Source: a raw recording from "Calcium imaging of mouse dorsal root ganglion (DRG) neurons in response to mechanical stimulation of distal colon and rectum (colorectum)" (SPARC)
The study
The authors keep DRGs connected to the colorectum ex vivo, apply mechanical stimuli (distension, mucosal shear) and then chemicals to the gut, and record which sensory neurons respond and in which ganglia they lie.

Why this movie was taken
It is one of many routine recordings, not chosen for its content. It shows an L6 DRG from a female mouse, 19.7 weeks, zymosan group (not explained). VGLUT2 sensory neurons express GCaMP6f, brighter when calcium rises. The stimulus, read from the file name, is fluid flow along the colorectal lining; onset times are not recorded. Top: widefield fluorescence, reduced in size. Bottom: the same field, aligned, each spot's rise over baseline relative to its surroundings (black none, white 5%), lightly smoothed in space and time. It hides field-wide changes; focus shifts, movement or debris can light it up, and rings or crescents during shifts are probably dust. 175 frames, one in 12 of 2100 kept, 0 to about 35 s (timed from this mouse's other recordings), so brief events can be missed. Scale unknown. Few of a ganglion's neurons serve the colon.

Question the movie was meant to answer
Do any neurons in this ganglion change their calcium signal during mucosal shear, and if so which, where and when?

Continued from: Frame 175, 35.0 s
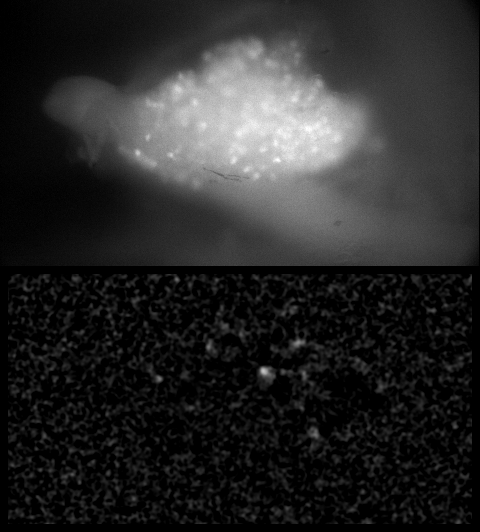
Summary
Sensory somata in this L6 ganglion relay signals from peripheral endings. When spikes invade a soma, voltage-gated channels admit calcium, GCaMP6f brightens, and pumps and exchangers then restore baseline.

A few spots are already bright at 0 s, the clearest near the stump, which fades by about 10 s. At about 5.6 s the main event begins: more than a dozen signals in the far-end and upper parts of the ganglion rise together within about half a second. Averaged fluorescence gains about 4% at the far end and 2% in the upper part by 6.4 s, but under 0.5% at the stump end. It falls by half in about four seconds and is nearly gone by 16 s. Single cells differ: the lower-margin neuron stays at the 5% display ceiling from about 6.8 to 10.3 s, its neighbour peaks at 10.5 s, and a third far-end cell fires a second bout, at the ceiling from about 13.7 to 17 s. An upper-middle neuron rises from 18.1 s, plateaus until about 23 s and is lost by 28.2 s. Weaker signals follow to the end.

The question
Yes, probably: a regional group of neurons raises its calcium from about 5.6 s (note at 5.8 s, peak near 6.4 s), and most of the stump half does not. Movement is an unlikely cause. A slight jolt precedes the rise, but a larger one at 11.5 s produces no regional brightening, and shifts or blurring of that size would change the region's light far less. A second shear recording of this ganglion also shows a single, smaller rise there, starting at about 8 s.

Shear is the leading cause but is not proved, because flow timing is unknown; a pressure change or a tug on the nerve could do the same. The cells active at 0 s and the bouts after about 18 s cannot be assigned to shear. Signals at the stump-side edge and the central spot, which lies beside a bright soma, are partly or wholly movement.

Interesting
1. The same far-end and upper regions also brighten in steps in this ganglion's two probable distension recordings. In other work 18% of L6 colorectal afferents, the muscular-mucosal class, respond to both distension and shear flow [PMC6513768]. Flow might instead have raised luminal pressure. Confidence is high that the regions match, low on cell class. Test: match single cells across trials while recording luminal pressure.

2. The shear-trial rise took about four seconds to halve, whereas after distension steps the region halved in under a second. Clearance is therefore fast enough that the slow decline probably reflects continuing, adapting firing, or flow that tapers. Confidence is moderate. Test: time-stamp the flow and record spikes from the same cells.

3. Some neurons fire late. One upper-middle cell holds its bout for several seconds, and one upper-margin signal cycles about every 1.7 s from 26 to 33 s. These may be after-discharge or spontaneous firing. Intracolonic zymosan causes colorectal hypersensitivity in mice [PMC3477568], but this movie has no comparison, and the sparse frames could distort the rhythm. Confidence is low. Test: record no-flow baselines at full frame rate in treated and control mice.

